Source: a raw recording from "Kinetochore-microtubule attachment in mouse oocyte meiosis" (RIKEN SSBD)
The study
The authors ask how attachments between kinetochores and spindle microtubules are regulated in space and time during meiosis I in mouse oocytes, looking at Aurora B/C kinases and the phosphatase PP2A.

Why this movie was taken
It is one of several recordings of oocytes expressing a PP2A regulatory subunit fused to three mEGFPs, PR72 in some and B56 in others, apparently to compare where the subunits localise. Here green is the PR72 fusion and magenta is H2B-mCherry (chromosomes). No drug or other treatment is stated. Left panel: confocal fluorescence, maximum projection of 17 planes 1.5 µm apart, so depth is lost and overlap need not mean contact. Right panel: transmitted light, middle plane only. 0.068 µm per pixel, 30 µm field; 60 frames about 15 min apart, 0 to 887 min. The stage at the first frame is not recorded. Whole-field jumps are probably microscope re-centring. Images are smoothed, gamma 0.8, with one fixed contrast per channel for this movie, so weak green may be mostly background; bleaching is uncorrected.

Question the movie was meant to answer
Where is the PR72 fusion relative to the chromosomes as meiosis proceeds, and does this change with time?

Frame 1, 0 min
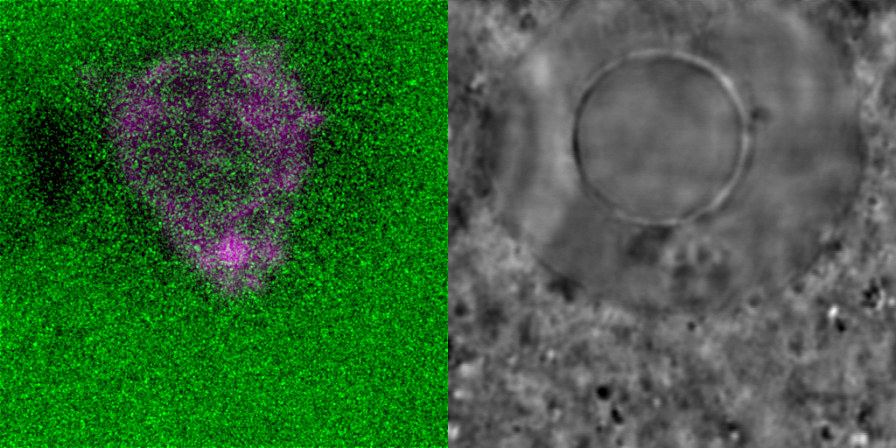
This is a fully grown mouse oocyte in prophase I arrest, its germinal vesicle still intact. The nucleus, about 25 µm across, is smooth against the granular cytoplasm and holds a round nucleolus of about 11 µm. H2B-mCherry marks diffuse chromatin draped around the nucleolus, with a dense clump against one side; no separate bivalents are resolved. This resembles the surrounded-nucleolus configuration, which in other work accompanies transcriptional silencing and competence to mature.

When CDK1 activity rises, such an oocyte normally breaks down its nuclear envelope, condenses its bivalents, builds a spindle without centrioles, and then segregates homologues into egg and polar body. Kinetochores must release wrong microtubule attachments and keep correct ones. Aurora B/C phosphorylation destabilises attachments, and PP2A opposes it. PP2A's regulatory subunits direct the enzyme to its sites, and B56 is known to bring it to kinetochores and centromeres. The movie asks where the PR72 form goes.

For now the PR72 fusion is spread through the cytoplasm, weaker over much of the nuclear area, and not concentrated on chromatin. The nuclear envelope probably limits its entry, but the signal is noisy, and cytoplasm above or below the nucleus may contribute to the projection. Envelope breakdown will test whether access alone brings PR72 to chromosomes.

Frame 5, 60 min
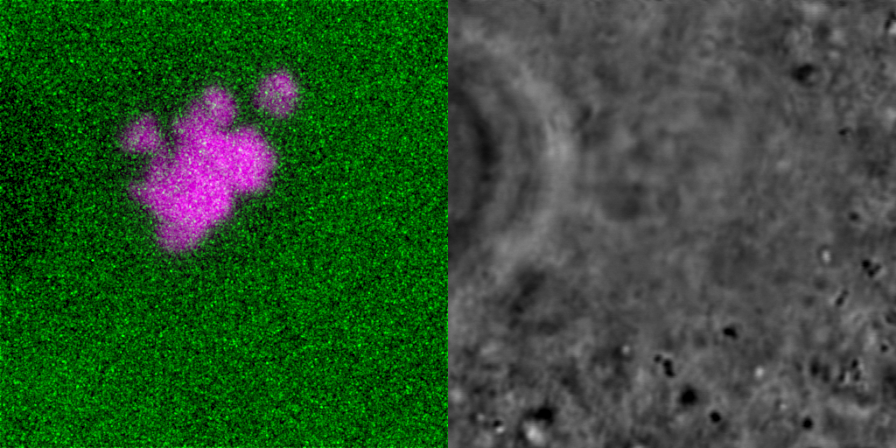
The oocyte has left prophase arrest: its germinal vesicle broke down between 30 and 45 min, the abrupt step expected when CDK1-cyclin B phosphorylates lamins and nuclear pores. Up to 30 min the nucleus and its nucleolus were intact. By 45 min both were gone and granular cytoplasm was moving into the space. CDK1 probably also dissolved the nucleolus by shutting down its rRNA machinery.

Chromatin that had draped around the nucleolus collapsed into a clump about 10 µm across. By 60 min H2B-mCherry is brighter and rounded lobes protrude, with two bodies about 3 µm wide apart from the mass, probably bivalents. Condensin-driven compaction would explain this, and early microtubules may be starting to sort them, though no spindle is visible.

The PR72 fusion now fills the former nuclear space almost evenly, supporting the envelope as the earlier barrier. Yet it forms no clear foci on chromosomes, so access alone has not visibly concentrated it there.

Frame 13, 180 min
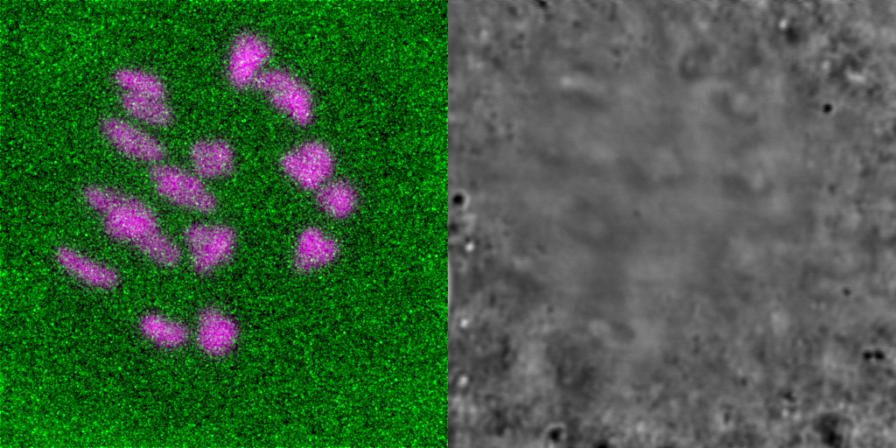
The oocyte is in prometaphase I, spreading its bivalents over what is probably a growing spindle. The chromosome clump loosens at 75 min and has largely separated by 105 min into distinct bodies around a gap, an arrangement that fits chromosomes pushed to the outside of an acentrosomal microtubule mass, as described in other mouse oocytes. About 14 bodies are countable at 180 min; overlap could hide the rest of the expected 20.

From 165 min several bivalents are elongated, about 4 µm by 2 µm, and share one orientation. This suggests microtubules are pulling homologues apart while chiasmata and cohesin resist. Streaks at 165 min and an organelle-poor zone around the chromosomes support a spindle, although tubulin is unlabelled. No metaphase plate has formed.

PR72 still shows no chromosomal foci, even with bivalents resolved. It looks slightly weaker among them than in surrounding cytoplasm, possibly through spindle exclusion, so any PP2A acting at kinetochores now probably relies on other subunits, such as B56.

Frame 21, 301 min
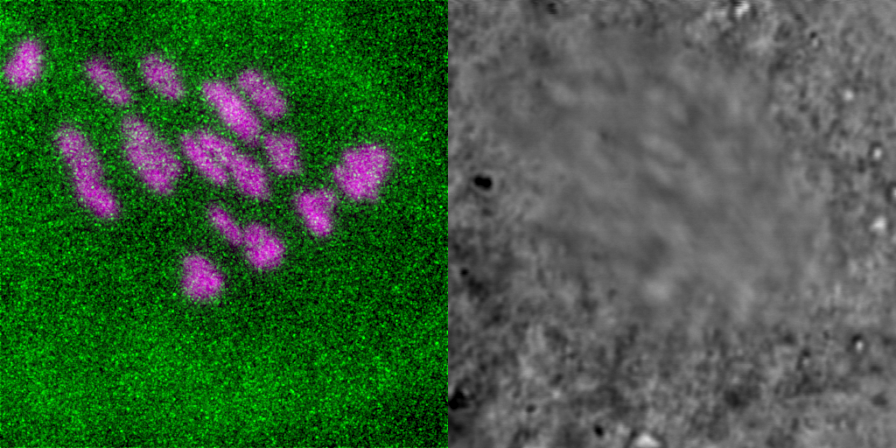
The oocyte remains in prometaphase I, bringing its bivalents into line with one axis, probably that of an increasingly ordered spindle. From 226 to 301 min most elongated bivalents turn together by about 25° to a steeper angle. By 256 min, streaks in the organelle-poor zone run roughly parallel to them, as expected if microtubules pull homologues toward opposite poles; the whole spindle or oocyte may have turned. About 18 bodies can be distinguished at 241 min, supporting the idea that overlap hid bivalents earlier.

Congression is incomplete: bivalents still cover about 24 µm along this axis, counting one well apart. Several at one end stay compact, perhaps lacking bipolar tension or seen end-on, so attachment correction is probably continuing.

PR72 depletion around the chromosomes deepens early in this interval: the signal among the bivalents is about a quarter below that of cytoplasm several micrometres away from 196 to 286 min, against a little over 15% at 180 min, and only about 13% below at 301 min. This strengthens the case for spindle exclusion, though not for a PR72-specific mechanism. Green speckle over chromatin resembles noise rather than kinetochore foci.

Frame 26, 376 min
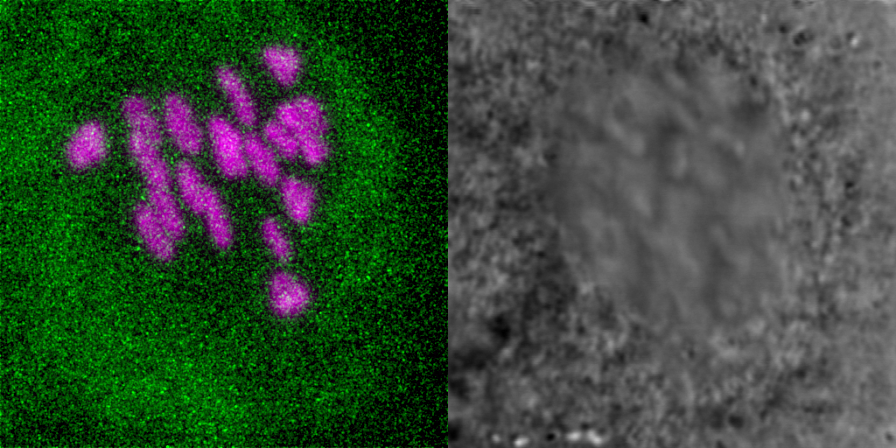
The oocyte is still in prometaphase I. Its bivalents are stretched along a shared axis but not gathered at an equator, so biorientation seems to be running ahead of congression. The group does shorten along the stretch axis, from about 24 µm at 301 min to 18 µm by 346 min, but then holds at 18–19 µm to 376 min, so gathering advances and then pauses. Rounded bivalents remain at both ends of the group and one lies well to the side. In other mouse oocytes, bivalents in the inner part of the spindle equator stretch before those in its outer part (PMC12457643), which may explain the round ones; unbalanced attachments or end-on views would look the same.

The spindle region has become better organised. The organelle-poor zone narrows from a diffuse area into a sharper oval, roughly 16 by 18 µm, with organelles packed around it. This probably reflects microtubule bundling and bipolar shaping, but tilting could also contribute.

PR72 is lower within this zone and forms a brighter band beside it by 361–376 min. That fits exclusion by the spindle or association with surrounding cytoplasmic material. It still forms no convincing foci at bivalent tips, where stretched kinetochores should lie.

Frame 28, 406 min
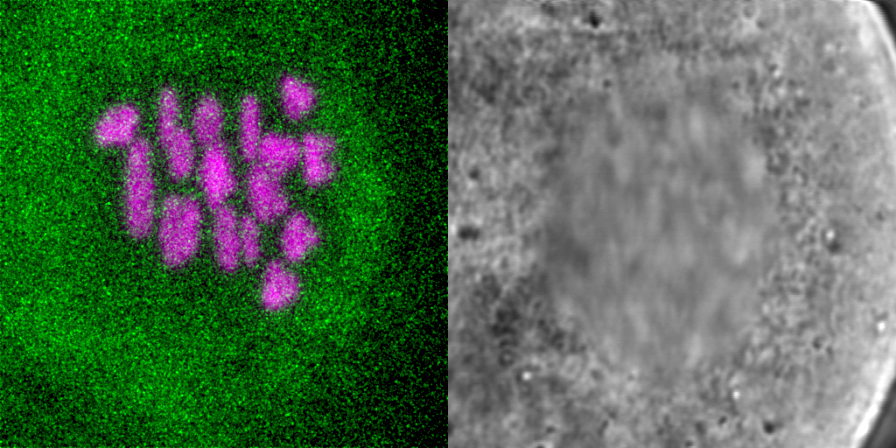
The oocyte is still in prometaphase I, holding its bivalents under tension without assembling a metaphase plate. Between 376 and 406 min the elongated bivalents swing together by about 20°, from oblique to nearly parallel with the spindle zone's longer dimension. Streaks in the organelle-poor zone turn with them, so the whole spindle, or the oocyte, has probably rotated, rather than each bivalent reorienting alone.

The group shortens a little more along this axis, from about 18 µm at 376 min to 17 µm at 391 min and 16 µm at 406 min, so congression is creeping forward. The bivalent lying to the side has moved in beside its neighbours, possibly as its attachments change, although in projection it may only overlap them. Rounded bivalents persist at the edges.

The oocyte surface is now in view, roughly 8 µm or more beyond the spindle zone, but re-centring or refocusing could explain this, so migration is not established. PR72 stays low around the chromosomes and highest in granular cytoplasm flanking the spindle, fading toward the surface, with no convincing kinetochore foci.

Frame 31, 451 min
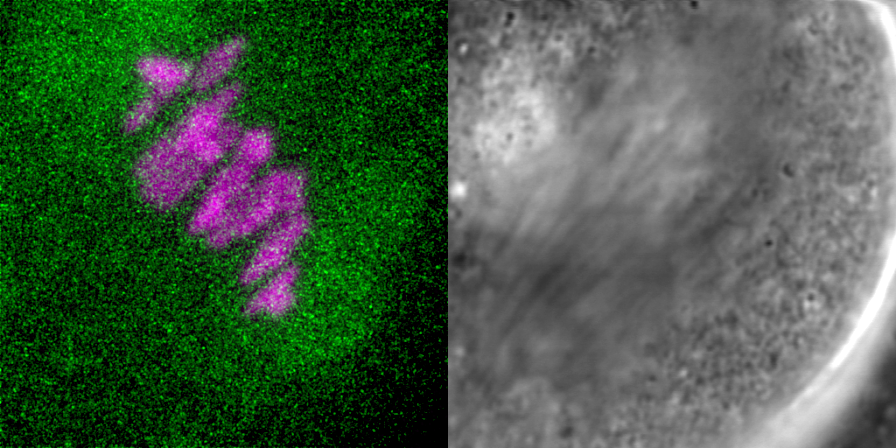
The oocyte appears to be completing most of its congression, reaching a metaphase I-like arrangement. At 421 min its bivalents are still scattered along the spindle axis. They draw together by 436 min, and by 451 min form a band about 18 µm long, broadly transverse to their shared stretch and mostly one or two bivalents deep. Kinetochore pulling balanced by polar forces would explain this, with correct attachments increasingly stabilised. The bivalents and the spindle streaks also swing obliquely together, so rotation into a more side-on view may exaggerate the speed of alignment. A compact bivalent at each end may still lack full tension. No homologues have separated, consistent with intact cohesin.

The organelle-poor zone now extends with long parallel streaks on both sides of the plate, as expected of a bipolar spindle. PR72 is brightest in cytoplasm beyond the plate's two ends and low along the spindle axis, strengthening spindle exclusion. It still forms no convincing kinetochore foci despite alignment.

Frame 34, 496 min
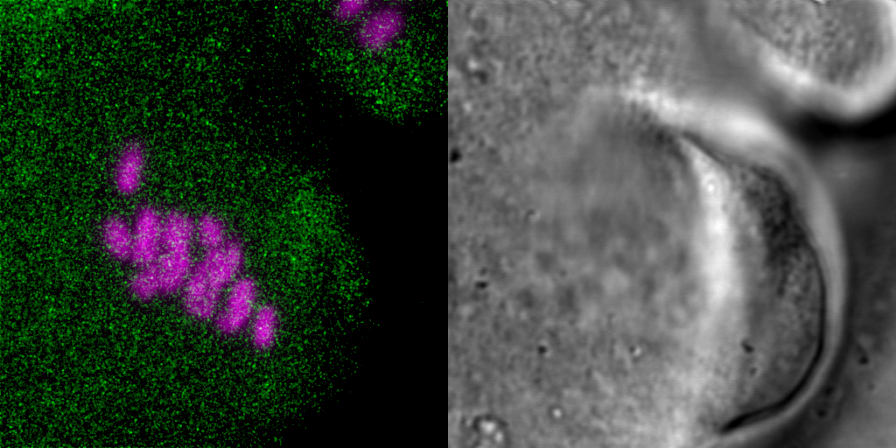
Between 481 and 496 min the oocyte probably enters anaphase I and separates its homologues. At 466–481 min it still holds a metaphase I-like plate, with long, taper-ended bivalents that suggest maximal tension. By 496 min the main group carries half the H2B signal of the plate, as expected once one of two homologue sets has left, and its bodies are shorter, discrete and roughly parallel, in a band about 14 µm long with one outlier. These are probably dyads moving poleward. APC/C-driven loss of securin and cyclin B, followed by separase cutting arm cohesin, would explain this. A B56-expressing oocyte from the same study makes the same change, halved H2B and short parallel bodies, in one 15-min step after metaphase I.

Part of a second chromosome group lies about 20 µm away in its own lobe of cytoplasm, probably the sister set in a forming polar body. Only its edge is in view, and the gap between the two looks deep for a division so young. The separation fell between frames and the view has jumped, so a switch of oocyte cannot be fully excluded.

PR72 is present around both groups, with no convincing foci on the dyads, where PP2A-B56 brought by Sgo2 is thought to protect centromeric cohesin (PMC7072534).

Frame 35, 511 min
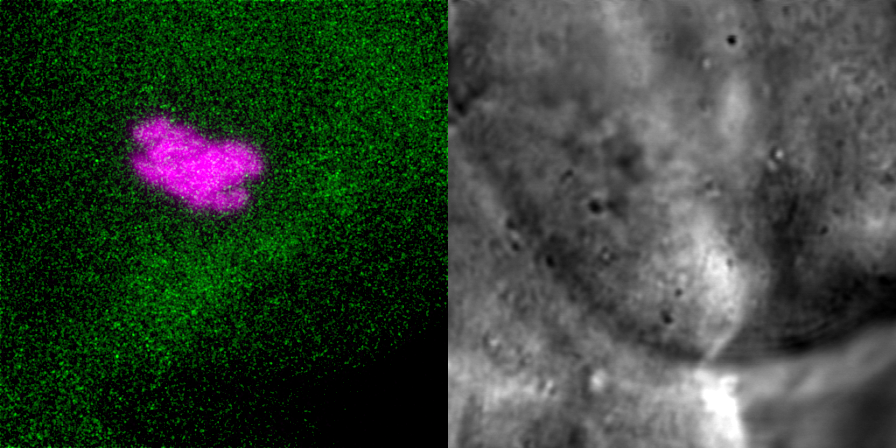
The oocyte's visible chromosomes have packed together, which best fits one homologue set in late anaphase or telophase I. The discrete dyads at 496 min, spread over about 14 µm with an outlier, are replaced by one bright lobed mass about 9 by 6 µm. Its total H2B signal matches the 496 min group and is about half that of the metaphase plate, so this is one set drawn together, not the whole complement collapsed. Sets converging at a spindle pole would bunch like this as CDK1 activity falls, while condensation persists toward meiosis II. In the B56-expressing oocyte from the same study, separated dyads also pack into a compact mass within 15–30 min.

A sharp cleft indents the cell outline near the mass and may be the cleavage furrow. The second set is out of view and the view has jumped again, so tilt could account for the cleft, and cell identity rests on the matching H2B amount.

PR72 remains cytoplasmic, with a brighter band several micrometres from the mass and lower signal beside it, possibly where spindle microtubules remain. It does not concentrate on the compacted chromosomes.

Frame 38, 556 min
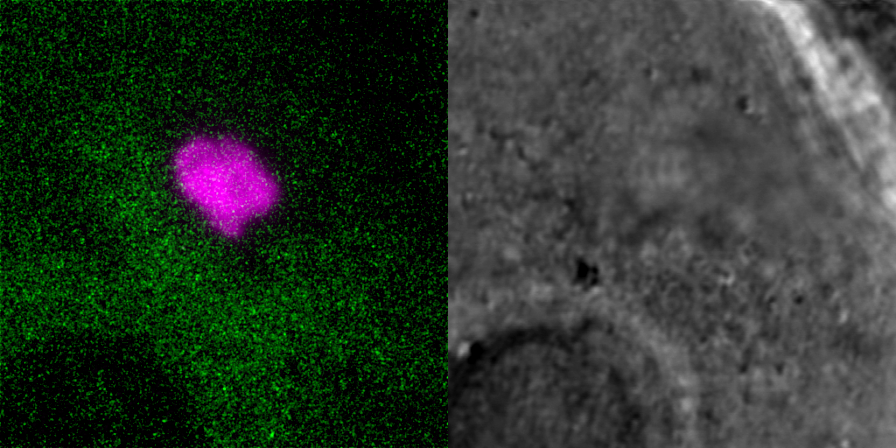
The oocyte keeps its chromosomes in one compact set for at least 45 min rather than respreading them. The lobed mass becomes smoother and rounder by 526–541 min, about 7 µm across, and changes little by 556 min. This persistence supports chromosomes clustered after anaphase I, before they realign on a meiosis II spindle. Abnormal chromatin collapse is less likely: H2B stays near half the metaphase I amount, and a B56-expressing oocyte from the same study stays clustered for about an hour at this stage before spreading its chromosomes again.

Chromosomes lie about 12 µm from the oocyte surface at 556 min, with smooth, organelle-poor cytoplasm between. A remaining spindle or actin-rich cortex might clear that region, but neither is labelled.

A smooth sphere about 16 µm across lies on the other side; it lacks H2B and largely excludes PR72. A similar body sat beside the nucleus and early spindle from the first frame, and other oocytes of this study carry one too, so it is probably an oil droplet left by injection. Its return favours this being the same oocyte, without proving it.

PR72 fills granular cytoplasm between sphere and chromosomes and is scarce toward the surface. It therefore still appears to follow bulk cytoplasm, with no chromosomal enrichment.

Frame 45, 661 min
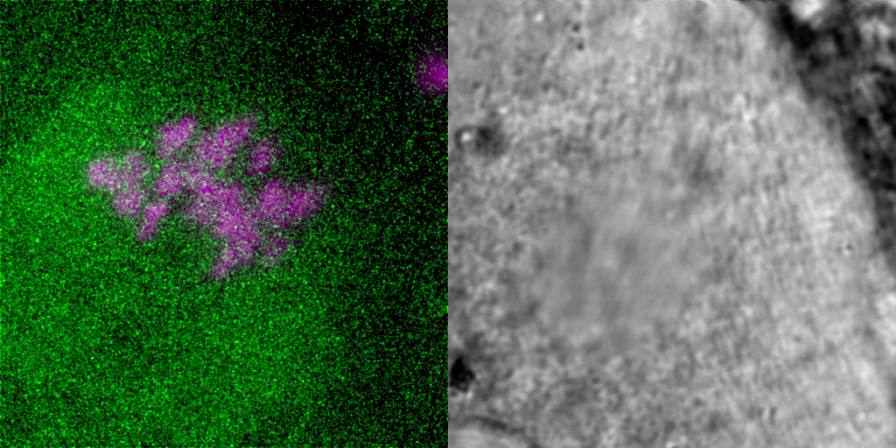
The oocyte has probably entered prometaphase II, spreading one set of dyads over a re-forming spindle. The compact chromatin persists to 571 min; at 586 min one body protrudes, and by 601 min discrete chromosomes span about 13 µm. They then rearrange more slowly into an irregular band about 16 by 11 µm. By 646–661 min many are elongated in a similar oblique direction, suggesting bipolar microtubule pulling on sister kinetochores. Rising CDK1 activity probably supports this assembly, and the smooth, organelle-poor zone beside the chromosomes may be the spindle. Alignment remains incomplete.

This reversible clustering further weakens the abnormal-collapse explanation. A separate H2B-positive body outside the oocyte at 661 min is probably first-polar-body chromatin, strengthening the case for completed meiosis I.

PR72 signal jumps by about half between 646 and 661 min, over chromosomes and cytoplasm alike. A single step of that size, with the diffuse H2B background rising too, is more likely a change of illumination or focal position than accumulation of the protein. PR72 stays diffuse, with no kinetochore enrichment; speckle over chromosomes probably comes from overlapping cytoplasm and noise.

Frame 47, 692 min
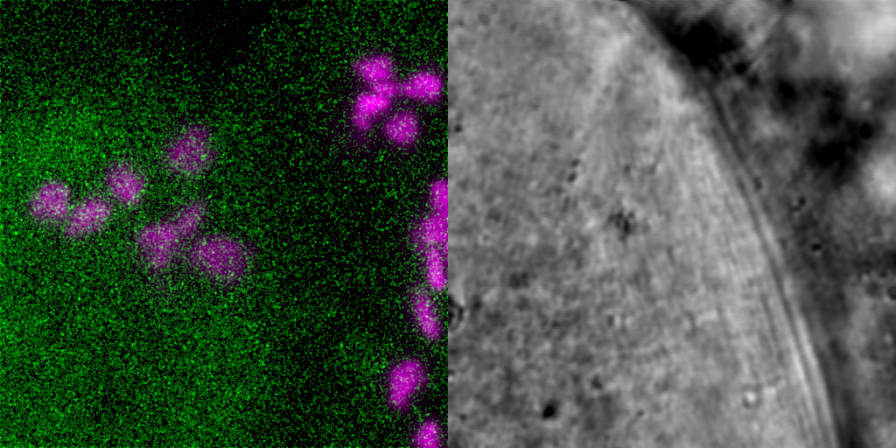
The egg probably remains in prometaphase II, while a second, dispersed chromosome set comes into view beyond its surface. H2B-mCherry shows two or more outlying bodies near each of two sites at 677 min and about ten by 692 min, condensed and discrete, mostly several micrometres outside the surface seen in the middle plane. First-polar-body chromosomes fit best, supporting completed meiosis I. However, they span at least 26 µm, so an unusually large or flattened polar body, or a neighbouring cell, remains possible.

The egg's own set thins from a crowded band to six or seven dim bodies. Because its smooth probable spindle zone also disappears, the imaged volume has probably shifted, leaving other dyads outside it. This does not show chromosome loss or anaphase II.

PR72 falls back by 677 min to its level before 661 min and then holds, so that rise was a single-frame fluctuation in illumination or focus, not expression. PR72 remains in egg cytoplasm, is weak around the outlying set, and forms no convincing foci on either set.

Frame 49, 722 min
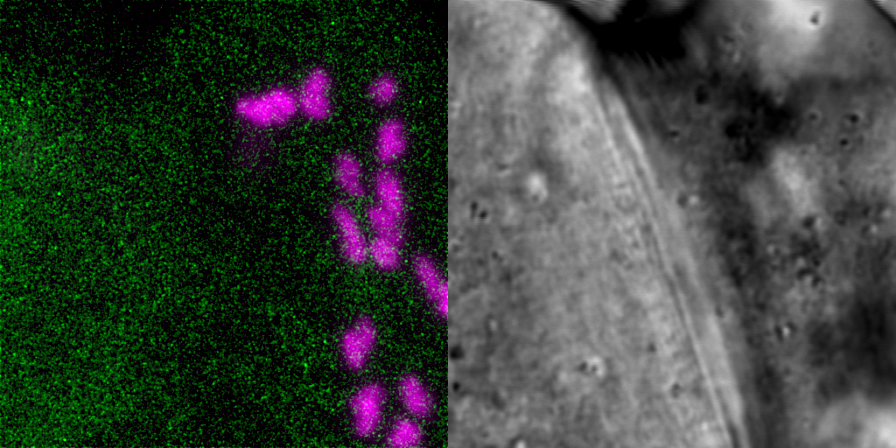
The chromosomes beyond the egg's surface stay condensed and separate, with 12–14 bodies now distinguishable. This fits one homologue set of 20 dyads in a first polar body, with some overlapping or out of view. Several are elongated, and a few lie roughly parallel, but they form no plate. The set extends over at least 24 µm, with no visible coordinated segregation. Persistent condensation suggests that this compartment has not re-formed an interphase nucleus.

The outlying set and the surface shift together by about 5 µm, while the egg's dyads dim by 707 min and leave view by 722 min. This fits re-centring, perhaps on the brighter set, so the egg's meiosis II stage can no longer be followed.

The polar-body assignment remains uncertain: the surface is drawn from one plane, so these chromosomes might lie under a wider part of the egg, or in a neighbouring cell.

PR72 remains strongest in egg cytoplasm, with only weak, diffuse signal around these chromosomes and no kinetochore-like foci.

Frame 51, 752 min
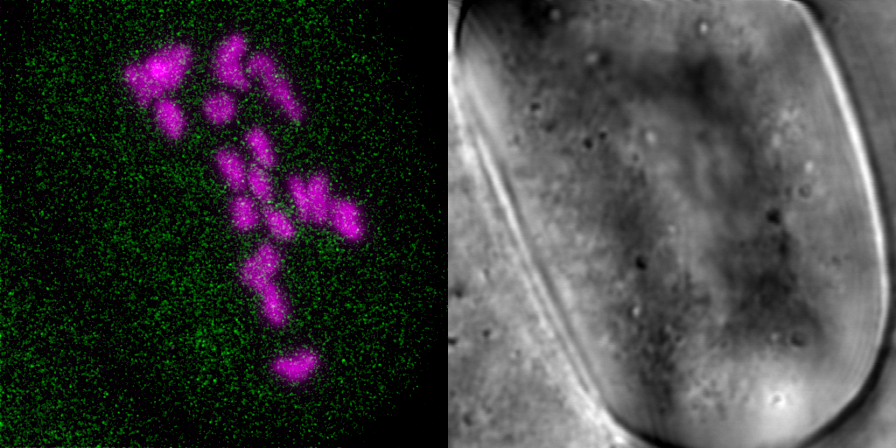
The first polar body is probably the cell that holds the outlying chromosomes: by 752 min they all lie inside one separate, membrane-bound cell, about 24 µm wide and at least 29 µm long, flattened against the egg. That is large for a polar body but far smaller than a typical oocyte. This makes both alternatives raised earlier, chromosomes under the egg or in a neighbouring oocyte, less likely, and supports completed meiosis I.

About 16–18 bodies can now be distinguished, approaching the 20 dyads of one homologue set. They shift relative to one another but remain a loose, roughly 24 µm band along the cell's long axis, without alignment or segregation. Residual microtubules may move them without forming an effective bipolar spindle, and their persistent condensation suggests some M-phase kinase activity.

PR72 is weakly diffuse in this cell, fading near its outer boundary, and so was probably partitioned with cytoplasm. It forms no convincing kinetochore foci.

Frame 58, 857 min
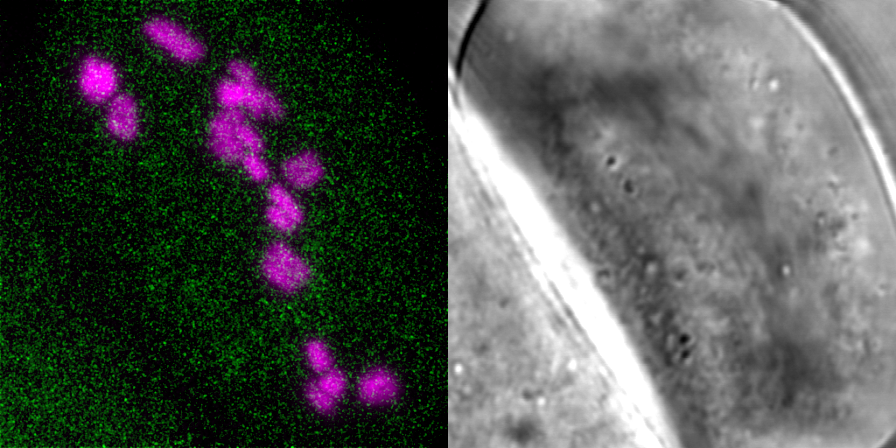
The probable first polar body still holds its chromosomes condensed and unsegregated, apparently in M phase but without a working division. They keep changing places, with an open ring near one end at 812 min that is gone by 827 min. The set stretches from about 24 to 30 µm along the cell, nearly all of it by 812 min, and then holds; by 857 min it has wider gaps and three bodies grouped at the far end. This is scattering, not two sets moving apart. Weak or disorganised microtubules, or cytoplasmic flow, could cause it. About 18 bodies are countable at 812 min, again close to 20 dyads; only 12–14 separate at 857 min, but total H2B is unchanged, so overlap is likelier than loss from the imaged volume.

The bright cleft between this cell and the egg widens steadily to roughly 3 µm. The two surfaces may be separating as the cell changes shape, but tilt or focus could also broaden the boundary.

PR72 stays weakly diffuse in this cell and stronger in the egg. It brightens in both at 857 min in one step, with a small rise in H2B background, so illumination or focus is the likely cause. It forms no convincing kinetochore foci, even on isolated chromosomes.

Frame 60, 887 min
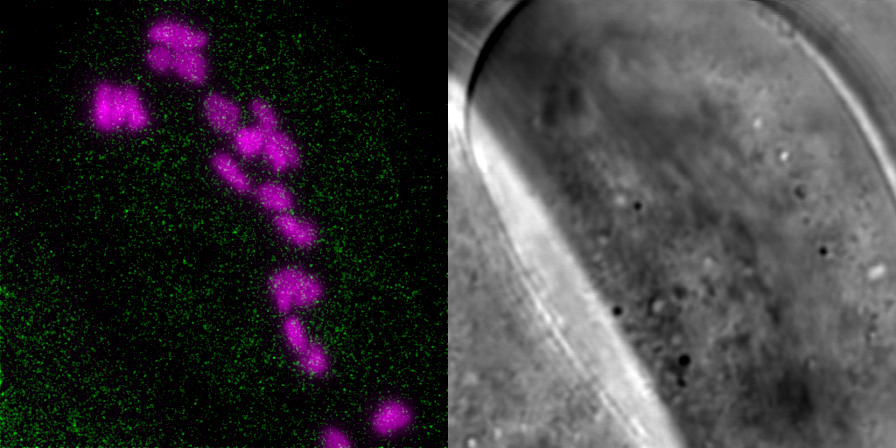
The probable first polar body ends the recording with its chromosomes still condensed and unsegregated, strung along its length. The crowded middle group spreads into separate bodies, and about 17–18 are distinguishable by 887 min, confirming overlap as the main reason for the low count at 857 min. The set now spans about 32 µm, little more than before, and reaches the limit of view. Chromosomes near the far end move differently: two outer ones shift outward while a neighbouring pair moves back about 2 µm. Individual shifts fit weak microtubule forces or local flow better than anaphase, which would separate two coherent sets. The cleft beside the egg broadens slightly.

PR72 drops back in both cells by 872 min to the level it had before 857 min, so the 857 min rise was a single-frame fluctuation rather than the start of a regulated loss; the slightly lower value at 887 min is within the earlier variation. Across the movie, PR72 stays diffuse and cytoplasmic, is often lower around chromosomes, and never forms convincing kinetochore foci. The egg's own final meiosis II stage remains unseen.

